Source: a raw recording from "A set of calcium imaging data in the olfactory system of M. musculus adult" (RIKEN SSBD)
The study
In vivo two-photon GCaMP imaging in adult mice of sensory neuron cell bodies, their axon terminals in glomeruli, and mitral/tufted cells, comparing activity during nasal airflow (natural breathing, artificial sniffing or continuous flow) and during odors at several dilutions.

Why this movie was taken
One recording of many in an odor dilution series, not chosen for what it shows. It films mitral/tufted cells (dendrites in glomeruli, inferred); GCaMP variant and genotype not recorded. Inferred from labels: amyl acetate 1:10000 and periodic airflow, one artificial sniff per 0.6 s. Odor times are not recorded; the first of six presentations is put at about 48 s from signals in sampled trials of the series. Both panels show the same 509 x 24 µm strip, 0.66 µm per pixel. Top: fluorescence (gray). Bottom: dF/F against 41-46 s: black no change, red +30%, yellow +80%, white +150% or more, blue -25%, cyan -50%. 188 frames, 0.106 s apart, each the mean of 3 scans, cover 41.0-60.8 s of 315 s. The dF/F has a 4 µm blur and no offset subtraction; motion and bleaching are uncorrected, so shifts can mimic signal changes.

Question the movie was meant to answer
Does fluorescence along the strip change during sniffing and around the inferred odor time, and if so where and when?

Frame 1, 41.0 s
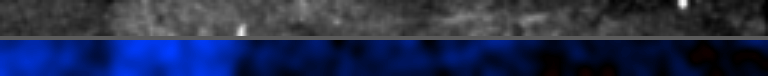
Mitral and tufted cells, the output neurons of the olfactory bulb, are filmed here through GCaMP, which brightens when calcium enters their dendrites during excitation. Each cell sends its main dendritic tuft into one glomerulus, where it receives glutamate from sensory axons that share one odorant receptor, while local interneurons limit and time the response. In other work, airflow alone drives sensory axons in about half of all glomeruli (reviewed in PMC13116878), so sniffing can impose a rhythm on glomeruli before any odor arrives. The experiment asks how dilute amyl acetate adds to, or competes with, that airflow-driven activity.

At 41.0 s, probably about 7 s before odor, one stretch of neuropil roughly 80 µm long stands out. It is brighter than the tissue on either side, and its size and fairly sharp edges suggest a slice through one glomerulus packed with labelled dendrites. Its calcium signal is well below its own 41-46 s average, by about a fifth. The neighbouring dim stretch is also low, while the far end sits near its average. The candidate glomerulus is therefore probably in a trough of ongoing, perhaps sniff-locked, activity. The sharp boundary argues against a uniform brightness drift, but a single frame cannot establish a rhythm or exclude tissue motion.

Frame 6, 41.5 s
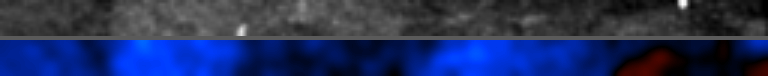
Mitral and tufted cell dendrites go through one brief calcium pulse, with different glomeruli peaking at different times. A fibrous stretch about 110 µm long, probably a second glomerulus, leads: it reaches roughly 20% above its average at 41.1 s and is already below it by 41.3 s. The candidate glomerulus starts rising at the same time but peaks about 0.1 s later, as does the dim neuropil beside it. Both stretches are back in a trough by 41.5 s.

The rise takes 0.1-0.2 s and the fall about 0.3 s, so the whole pulse fills most of one sniff period. This fits airflow-driven glutamate release followed by calcium clearance, probably with local inhibition shortening the response. It supports the trough suggested earlier, though one cycle cannot prove sniff-locking. The lag could reflect differences in receptor input or inhibition.

A small patch beyond the fibrous stretch dips as the fibrous stretch falls and the candidate glomerulus is still raised, then recovers. It may be inhibited in antiphase, but focus shifts could also do this. Sharp borders and staggered peaks argue against motion for the main pulse.

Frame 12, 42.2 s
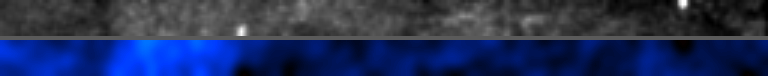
Mitral and tufted dendrites repeat the calcium pulse about 0.6 s after the last one, with the same order between the two candidate glomeruli. This matches the artificial sniff period and strengthens the case for airflow-locked input, though two cycles without a sniff trace are not proof.

The fibrous glomerulus again leads, crossing its average by 41.6 s and peaking near +25% at 41.7 s, higher along a branching, probably dendritic process within it. The first glomerulus is still low at 41.6 s, peaks near +15% around 41.7-41.8 s, then falls to its deepest trough by 42.2 s. The neuropil between them behaves as a third, later unit: it is weakly raised at 42.0 s, when both neighbours have returned to average. Different receptor inputs or local inhibition could set these delays.

The small patch beyond the fibrous stretch rises slightly with it at 41.7 s, begins to dip at 41.8 s and is about 10% low by 42.1-42.2 s, when its neighbours are low too. True antiphase inhibition therefore remains uncertain. Bright spots stay in place, arguing against sideways motion but not focus shifts.

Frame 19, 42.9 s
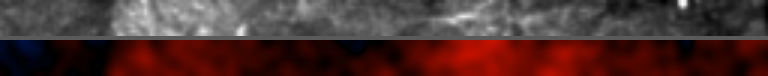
Mitral and tufted dendrites complete a third calcium pulse and begin a fourth. The fibrous glomerulus peaks at about 41.1, 41.7 and 42.3 s and is high again at 42.9 s. This 0.6 s spacing makes sniff-locked input the best explanation, with the odor probably still about 5 s away.

The order also holds. The fibrous glomerulus peaks at 42.3 s, the first glomerulus at 42.4 s, and the neuropil between them stays raised at 42.5 s, when the fibrous stretch is already below average. By 42.7 s nearly the whole strip is low. At 42.8 s parts of the fibrous stretch have regained their average while the first glomerulus is still in its trough. A repeatable lag suggests that each glomerulus has its own timing, set perhaps by receptor input or local inhibition; calcium alone cannot separate these.

The small patch beyond the fibrous stretch now moves with its neighbours: it is near average during the pulse, about 10% low in the 42.7 s trough and raised with the fibrous glomerulus at 42.9 s. This weakens the antiphase inhibition suggested earlier.

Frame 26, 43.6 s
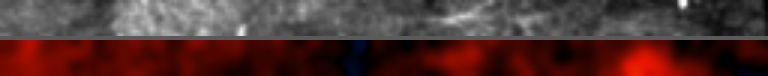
Mitral and tufted dendrites finish the fourth pulse and start a fifth on the same 0.6 s rhythm, further supporting sniff-locked excitation before the inferred odor time. The fibrous glomerulus is high at 42.9 s, the first glomerulus peaks at 43.0 s, and the neuropil between them is still raised at 43.1 s. All fall below average by 43.3 s, the first glomerulus by about a quarter. The fibrous glomerulus recovers first, at 43.4 s, and peaks at 43.5 s. Fast calcium clearance plus local inhibition could explain the steep fall, although a focus shift may add to it; the two brightest spots hardly dim, which argues against a loss of illumination.

The new event is in the small patch beyond the fibrous glomerulus: it is low at 43.4 s, then rises to about +20%, and +30% at its core, at 43.6 s as its neighbour declines. This could be delayed excitation, perhaps released from inhibition, in a separate group of dendrites. Its first strong pulse needs repeating before a focus shift can be dismissed.

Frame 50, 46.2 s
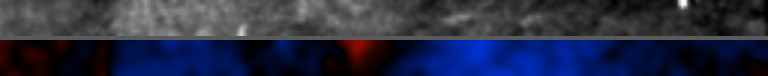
Mitral and tufted dendrites keep cycling between excitation and calcium clearance on the 0.6 s rhythm, probably still before odor. The fibrous glomerulus is high at 44.1 and 45.3 s, where peaks were expected, and both glomeruli are low at 44.5 and 45.8 s. At 44.9 s the fibrous stretch is around or below average while the first glomerulus is slightly raised, which fits its usual lag.

At 45.3-45.4 s the first glomerulus reaches about +30%, well above the fibrous one, and it is large again, about +25%, on the next sniff. Its input or local inhibition may vary from sniff to sniff; two large pulses are not a trend.

A narrow patch in the intervening neuropil is raised at 44.5 and again at 46.2 s, while both neighbours are low. This strengthens the case for a late-responding unit, probably only part of that neuropil. The patch beyond the fibrous glomerulus pulses strongly again at 45.2 s, to about +20%, this time in step with the fibrous glomerulus and before the first one. Its pulse is therefore not always delayed, which weakens delayed excitation and release from inhibition as the explanation there.

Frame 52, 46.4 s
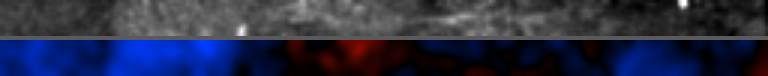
Mitral and tufted dendrites pass through the bottom of one sniff cycle and begin the next, in the usual order. Calcium falls further in both glomeruli by 46.3 s, to about a fifth below average. At 46.4 s most of the fibrous glomerulus is back near average and its elongated processes brighten, while the first glomerulus stays in its trough. This recovery fits the pulse due near 46.5 s, so the rhythm has held over about nine cycles, probably without odor.

The intervening patch stays weakly raised throughout, even at the deepest point of its neighbours' trough. Slower calcium clearance or weaker inhibition may prolong its response, so "late pulse" may be too narrow a description, though slow focus drift is possible.

The patch beyond the fibrous glomerulus is already about 10% low at 46.3 s and stays there while that glomerulus recovers. It was also low at 43.4 s, five sniffs earlier at the same phase. Because the dip starts in the shared trough, it looks more like a missing or late pulse than inhibition triggered by its neighbour's recovery.

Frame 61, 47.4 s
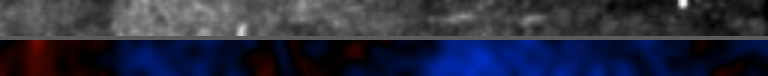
Mitral and tufted dendrites go through two more pulses about 0.6 s apart, with no lasting departure from the airflow rhythm and so no sign yet of an odor response. Both glomeruli are high at 46.5 s and low at 46.9 s. The fibrous one then leads again at 47.0 s, while the first is still near or below average, and both are high at 47.1 s.

The dim neuropil beside the first glomerulus stays raised at 46.7 and 47.4 s, after that glomerulus has fallen. It also rises later, so its dendrites are probably excited a few hundredths of a second after their neighbour instead of merely clearing calcium more slowly. The intervening patch falls below average at 46.9-47.0 s, so its earlier raised signal was not steady.

The patch beyond the fibrous glomerulus rises to about +10%, nearer +20% at its core, at 46.7 s, about 0.2 s after the fibrous peak, and is back near average in the others' trough. This supports occasional excitation of separate dendrites. It is not raised at 47.4 s, near the same phase, so the response varies between sniffs, or focus contributes.

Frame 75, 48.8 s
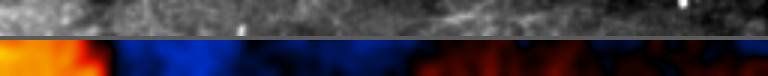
Mitral and tufted dendrites in the dim neuropil beside the first glomerulus are suddenly and strongly excited, probably the first odor response in this strip. Their calcium signal follows the usual sniff rhythm, with the usual lag, until a trough at 48.7 s that is shallower than most. Within one frame it then jumps to about +55% at 48.8 s, the largest rise so far. Amyl acetate probably activates receptors feeding this stretch, adding glutamate to the airflow drive. The timing fits the inferred odor onset near 48 s, but one rise cannot show that the response lasts.

The rise falls away steeply toward the border with the first glomerulus, which is still about 15% below average. This stretch is therefore probably a separate glomerulus, cut off by the strip's end, rather than loose neuropil as I implied earlier. It now rises before its neighbour instead of with or after it, and together with the fibrous glomerulus, as stronger input could cause. Fixed bright spots argue against sideways motion.

The fibrous glomerulus is only mildly raised, as expected early in its pulse, and the first glomerulus's trough also fits its usual lag, so neither shows clear odor excitation or inhibition. Before this, at 48.3 s, the patch beyond the fibrous glomerulus gave another pulse of about +15%, in step with its neighbour.

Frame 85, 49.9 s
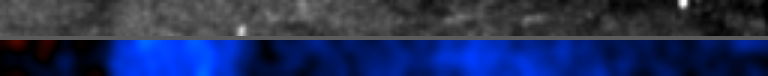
Mitral and tufted dendrites in the edge glomerulus now respond on two successive sniffs, which strengthens the case for an odor response. Their calcium peaks near +90% at 48.9 s and, somewhat smaller, near +75% at 49.6 s, about one sniff apart, and falls almost to average at 49.4 and 49.9 s. Amyl acetate therefore seems to enlarge the airflow-timed pulses rather than hold the cells continuously active. Each sniff probably delivers a fresh burst of receptor input, and fast calcium clearance, perhaps helped by inhibition, empties the dendrites before the next. On both sniffs the edge glomerulus rises as early as the fibrous one and before the first, instead of last.

The first glomerulus barely exceeds its average at 49.0 and 49.6 s, then drops by its usual quarter at 49.4 and 49.9 s. Its swing is about two thirds of normal, so its peaks are cut while its troughs are not deepened. Interneurons driven by the active neighbour could inhibit it, but the weakening is not confined to it. The neuropil next to it also pulses weakly on both sniffs, and the fibrous glomerulus, normal at 48.9 s, reaches only about +6% at 49.6 s. A change in airflow when the odor valve switches could therefore also contribute.

Beyond it, a small patch stays about 10% low from 49.3 to 49.8 s, possibly from local inhibition, though its earlier responses were variable.

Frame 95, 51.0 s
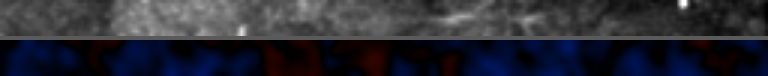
Mitral and tufted dendrites in the edge glomerulus lose their enlarged pulses and for a moment nearly stop following the sniffs, while the other two glomeruli keep going. At 50.2 s, one sniff after the 49.6 s peak, the edge glomerulus only regains its average, where before odor it usually reached +10-15%. It is about 20% low at 50.5 s and barely above average on the next pulse, at 50.7-50.8 s. The inferred odor response therefore lasted two sniffs here and left even the airflow pulse reduced. The odor may have ended, and receptor adaptation or local inhibition may have depressed what followed; odor timing is not recorded.

As the edge glomerulus quiets, the first glomerulus returns to a full-sized pulse of about +20% at 50.2 s. This recovery makes bleaching an unlikely cause of its earlier weak pulses and fits release from neighbour-driven inhibition, though a change in airflow, focus shifts or sniff-to-sniff variation remain possible. Its next pulse is smaller, about +15% at 50.7 s.

The fibrous glomerulus still leads: it is already about +25% at 50.6 s, when the first is below average. By 51.0 s most of the strip is near average.

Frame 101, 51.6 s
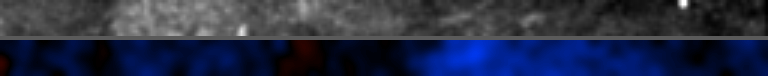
Mitral and tufted dendrites across the strip run one full airflow-timed pulse, and the edge glomerulus takes part more weakly than before the odor, so its inferred odor response has not returned. Its calcium is about a fifth below average at 51.2 s, still slightly low at 51.3 s when the first glomerulus is already up, and reaches only about +6% at 51.4-51.5 s, roughly half its usual pre-odor peak. It now follows its neighbour, as before the inferred odor, instead of leading it, which fits loss of the extra receptor drive.

The fibrous glomerulus peaks at 51.3 s, on schedule, and the first glomerulus at 51.4 s. The first swings from about 20% below to 20% above average within 0.2 s, including a brightening dendritic process. This full-sized pulse supports recovery from its earlier weakening, though inhibition by the edge glomerulus remains a guess.

The intervening neuropil is still raised at 51.5 s, when the fibrous stretch is already falling. Beyond that stretch, the small patch stays slightly low at 51.3-51.4 s while its neighbours are raised, modestly supporting sniff-timed inhibition, without excluding focus shifts.

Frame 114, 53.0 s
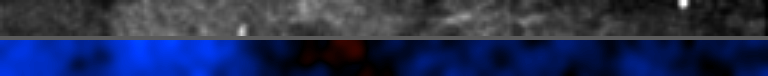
Mitral and tufted dendrites run two more airflow-timed pulses, about 0.6 s apart, and the edge glomerulus shows no renewed odor-sized response. It reaches about +11-13% at 52.0 and 52.5 s, back to its pre-odor size, and rises with or after the first glomerulus instead of ahead of it. The extra receptor drive inferred near 48.8 s has probably gone, and the depression that followed it has lifted within about four sniffs, leaving the airflow input.

The first glomerulus reaches about +20-25% on both pulses, with a narrow process within it, probably a dendrite, brighter still. Its pulses have thus stayed full-sized since the edge glomerulus quieted, and its drop to about 20% below average at 53.0 s is an ordinary trough.

The fibrous glomerulus keeps its lead: it regains its average at 51.8 s while the edge glomerulus is low, and is back near average at 52.0 s while the first is high. Part of the intervening neuropil gives a clear late pulse at 52.9 s, about +10%, while both neighbours are some 15% low, again fitting late or slowly cleared calcium. The small patch beyond the fibrous stretch dips slightly at 52.0 s but rises weakly with its neighbours at 52.5 s, which weakens the case for regular sniff-timed inhibition.

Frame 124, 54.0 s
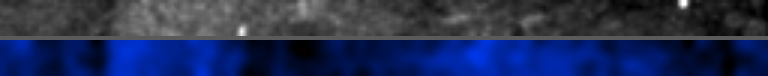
Mitral and tufted dendrites complete two more airflow-timed pulses, with no return of the odor-sized response in the edge glomerulus. The first glomerulus is high at 53.2 and 53.7 s and well below average at 53.5 and 54.0 s, so each calcium rise is cleared within one sniff. Its second pulse is among its largest, about +30% and more along a narrow, probably dendritic process. It reached nearly the same size at 45.4 s, before the inferred odor, so sniff-to-sniff variation is enough to explain it.

The edge glomerulus lags again: it is still near average at 53.7 s, when its neighbour is high, and slightly raised at 53.8 s. This is the reverse of its order at 48.8 s and fits weak airflow input without added odor drive. The fibrous glomerulus falls below average by 53.3 s, before the others.

The small patch beyond it is below average through the first pulse, falls to about 15% below in the 53.4-53.5 s trough and only approaches its average on the second pulse. That looks more like a lowered baseline, from suppression or focus drift, with a weak rhythm on top than inhibition timed to each sniff.

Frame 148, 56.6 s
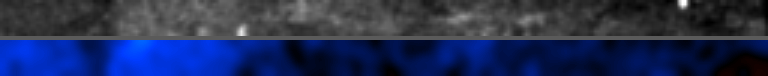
Mitral and tufted dendrites keep following the airflow rhythm, with no renewed odor-sized response on any of these sniffs. The fibrous glomerulus is about 20% above average at 54.9 and 56.1 s, roughly two sniffs apart, and its elongated processes brighten each time. It is already near or below average at 54.4 and 55.7 s, when the edge glomerulus is raised or near average, so the usual order holds. The first glomerulus's peaks are smaller on these sniffs, about +11-13%, without any active neighbour, so its pulse size varies on its own.

The edge glomerulus reaches only about +8%, and at 54.9 s it is still slightly low while its neighbours are up. This fits weak, late airflow input. At 56.6 s it and the first glomerulus are about 20% below average, while the fibrous one is only mildly low, probably recovering first.

Part of the intervening neuropil stays raised at 54.4-54.6 s while both neighbours fall, again fitting late or prolonged excitation. The patch beyond the fibrous glomerulus rises slightly at 55.0-55.1 and 56.1 s, so the sustained suppression suggested earlier now looks unlikely.

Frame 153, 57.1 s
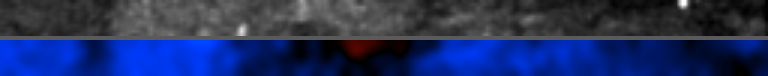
Mitral and tufted dendrites run one full airflow-timed pulse, with four groups excited in sequence within a single sniff. The fibrous glomerulus peaks first, at 56.7 s, one sniff after its 56.1 s high, as its branching process brightens. The first glomerulus peaks at 56.8 s, near +20%, and the edge glomerulus only at 56.8-56.9 s, barely above average. That weak, late response gives no sign of renewed odor drive.

The patch in the intervening neuropil is near average during its neighbours' peaks, then rises weakly at 57.0 s and stays up at 57.1 s while both glomeruli fall to about 20% below average. On this sniff, slow clearance of an early pulse cannot explain it, so delayed excitation fits better, perhaps through late receptor input or release from inhibition.

Beyond the fibrous glomerulus, the small patch dips at 56.8-56.9 s, again consistent with sniff-timed inhibition but too variable between sniffs to exclude focus shifts.

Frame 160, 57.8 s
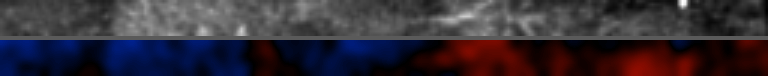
A separate group of mitral or tufted dendrites beyond the fibrous glomerulus gives a strong calcium pulse of its own while the rest of the strip is quiet. It is near average at 57.6 s, then jumps to about +15%, and over +30% at its core, at 57.7 s, when the first glomerulus is about a quarter below average. Its rounded outline, roughly 40 µm across here, suggests the edge of another glomerulus rather than a loose patch, and the bright spot beside it stays in place and nearly steady, which makes a focus shift less likely. This pulse comes about 0.4 s after the fibrous peak, but the one at 43.6 s came about 0.1 s after, and those at 45.2 and 48.3 s came with it. That weakens my idea of fixed, sniff-timed inhibition and release; irregular input or local inhibition may set its timing.

The other glomeruli keep the airflow order: the fibrous one rises at 57.2 s, both are high at 57.3 s, and the edge glomerulus reaches about +8% at 57.4 s. The intervening neuropil gives no late pulse this time. By 57.8 s the fibrous glomerulus leads again.

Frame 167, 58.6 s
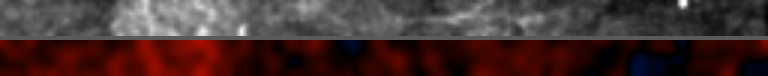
Mitral and tufted dendrites run one airflow-timed pulse and most of the next, still without odor-sized excitation in the edge glomerulus. The fibrous glomerulus is up at 57.9 and again, more strongly, at 58.5 s, near +20%. In between, the first and edge glomeruli are still about 20% below average at 58.4 s, when the fibrous one has already recovered. The first glomerulus then swings above average within about 0.1 s, too fast for drift, but the edge glomerulus stays low until 58.6 s. Weaker or later airflow input could explain that delay.

The intervening neuropil behaves almost oppositely on this first sniff: it is low at 57.9 s, when its neighbours are up, and briefly, weakly raised at 58.1 s, as both fall below average. That again favours delayed excitation over slow clearance.

The dendrites beyond the fibrous glomerulus end their pulse by 57.9 s and are slightly low at 58.4 s, one sniff later, so they probably respond only on some sniffs.

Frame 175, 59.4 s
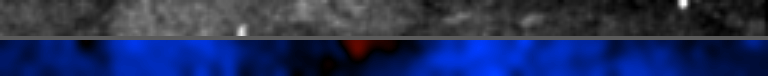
Mitral and tufted dendrites run another complete airflow-timed pulse in the familiar sequence, and the edge glomerulus again shows no odor-sized response. Calcium falls across most of the strip by 58.9 s, by about a quarter in the first glomerulus. The fibrous glomerulus recovers first, rising above average at 59.0 s. The first glomerulus follows, peaking near +20% at 59.1 s as a narrow, probably dendritic process brightens, and the edge glomerulus is only slightly raised at 59.2-59.3 s. By 59.4 s all three are low again.

The intervening neuropil is mostly near average at 59.1 s, then rises at 59.3 s while the fibrous glomerulus is already about 10% low. Its rise as its neighbours fall again favours delayed excitation over slow clearance, through late receptor input or release from inhibition.

The dendrites beyond the fibrous glomerulus rise weakly at 58.7 s, dip at 59.0-59.1 s and show no pulse afterwards. This supports intermittent responses, although focus shifts could contribute to such small changes.

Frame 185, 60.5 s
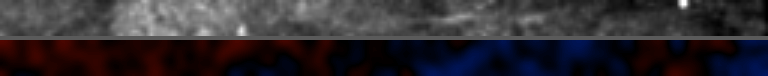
Mitral and tufted dendrites run two more airflow-timed pulses, and the edge glomerulus still shows no odor-sized response. The fibrous glomerulus leads both: it is already near +20% at 59.6 s, when the first glomerulus is only slightly up and the edge glomerulus is still low. The first follows to about +20% at 59.7 s. After the next trough, the fibrous one is back near average at 60.2 s while the other two remain some 15-20% low, then reaches about +25% at 60.3 s. By 60.5 s it has dropped slightly below average, whereas the edge glomerulus, raised only to about +5% at 60.4 s, is still up, again last. Different receptor inputs or local inhibition could set this lasting order; the enlarged pulses near 49 s remain the only likely odor response.

The late patch in the intervening neuropil shows no clear pulse of its own on either sniff, so its delayed excitation is probably intermittent. Beyond the fibrous glomerulus, the dendrites are slightly low at 59.6-59.7 s but not at 60.3 s, which argues against inhibition on every sniff.

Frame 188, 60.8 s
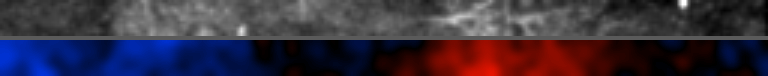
Mitral and tufted dendrites clear one sniff's calcium and start the next pulse, still in the usual order. The fibrous glomerulus falls about a fifth below average by 60.7 s, then jumps to about +17% within 0.1 s as its branching processes brighten, about one sniff after its 60.3 s peak. Such a steep rise suggests a synchronous burst of airflow-driven glutamate. The first glomerulus drops by about a quarter at 60.7 s, with sharp borders on both sides, and has only begun to recover at 60.8 s. The edge glomerulus is still about 15% low, again last.

The intervening neuropil gives no late pulse, and the dendrites beyond the fibrous glomerulus stay near average, which fits intermittent responses in both.

Across the recording, airflow probably drives the fibrous and first glomeruli on every sniff, while the clearest likely odor effect is the edge glomerulus's enlargement on two sniffs, 48.8 to 49.8 s, followed by a few sniffs of reduced pulses. Without recorded odor times or repeats, that link stays inferred.

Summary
Mitral and tufted cells collect glutamate from receptor-specific sensory axons in glomeruli, where interneurons limit and time their output. GCaMP shows calcium rising and clearing in their probable dendrites every 0.60 s, matching the inferred artificial sniff period. The rhythm is present from the first pulses at 41.1-41.8 s and persists, sniff by sniff, to 60.8 s, so airflow-driven input is the best explanation.

The order is fairly stable. The fibrous glomerulus leads, the first glomerulus follows by about 0.05 s, and the edge glomerulus by about 0.1 s. Part of the intervening neuropil often rises as its neighbours fall. A group beyond the fibrous glomerulus pulses strongly only on some sniffs (43.6, 45.2, 48.3, 57.7 s), at no fixed phase.

At 48.8 s the edge glomerulus breaks this order, rising strongly as early as the fibrous one and before the first. It peaks near +90% at 48.9 s and +75% at 49.6 s, while the first glomerulus pulses at about two thirds of its usual size. By 50.2 s the enlargement is gone and the edge glomerulus barely follows the sniff; its airflow pulse regains its pre-odor size by about 52 s. The first glomerulus is back to full size at 50.2 s.

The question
The movie answers partly. For sniffing, the answer is fairly clear: calcium signal rises and falls across most of the strip at 0.60 s intervals, with different local timing. The average swing is about 45 percentage points in the first glomerulus, 35 in the fibrous and 28 in the edge one. Sideways movement is negligible, well under 1 µm. Without a sniff trace, phase is unknown, and airflow-linked focus movement is not fully excluded.

Near the inferred odor time, the edge glomerulus changes most, on two sniffs from 48.8 to 49.8 s; it is near average at 50.2 s. Smaller changes accompany it: weaker pulses in the first glomerulus and adjoining neuropil on both sniffs, and in the fibrous glomerulus on the second. The timing, size and steep border of the edge response fit an odor response, but a single inferred presentation without recorded odor times or a blank cannot establish the cause.

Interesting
1. The first glomerulus weakens while the edge glomerulus is strongly active (48.9-49.6 s), then recovers at 50.2 s. This could be inhibition between glomeruli through interneurons, though in other work strong lateral inhibition comes from only about 5% of surrounding sites (PMC6367436), and weaker airflow during odor delivery could also lower pulses outside the edge glomerulus. Confidence is low, from one episode. Test whether it repeats across presentations and concentrations but not with a blank, then silence periglomerular or short-axon cells.

2. Part of the intervening neuropil rises while its neighbours are low (46.2, 52.9, 57.1 s), and sometimes starts below or near average during their peaks (57.9, 59.1 s). Late receptor input or release from inhibition could explain this. Confidence is moderate for the delay, low for the mechanism. Image sensory terminals and mitral/tufted dendrites together in two colours with a sniff trace, and locally block GABA receptors.

3. The edge glomerulus rises 0.06-0.08 s earlier than usual on both enlarged sniffs. Stronger input may advance activity within the sniff, a possible intensity code; in other work, higher concentration shortens latency in mitral but not tufted cells (PMC6306510). Confidence is moderate for the advance, low for a code, because it is less than one frame on two sniffs. Measure onset phase across dilutions at a faster frame rate, with a structural marker to check focus.

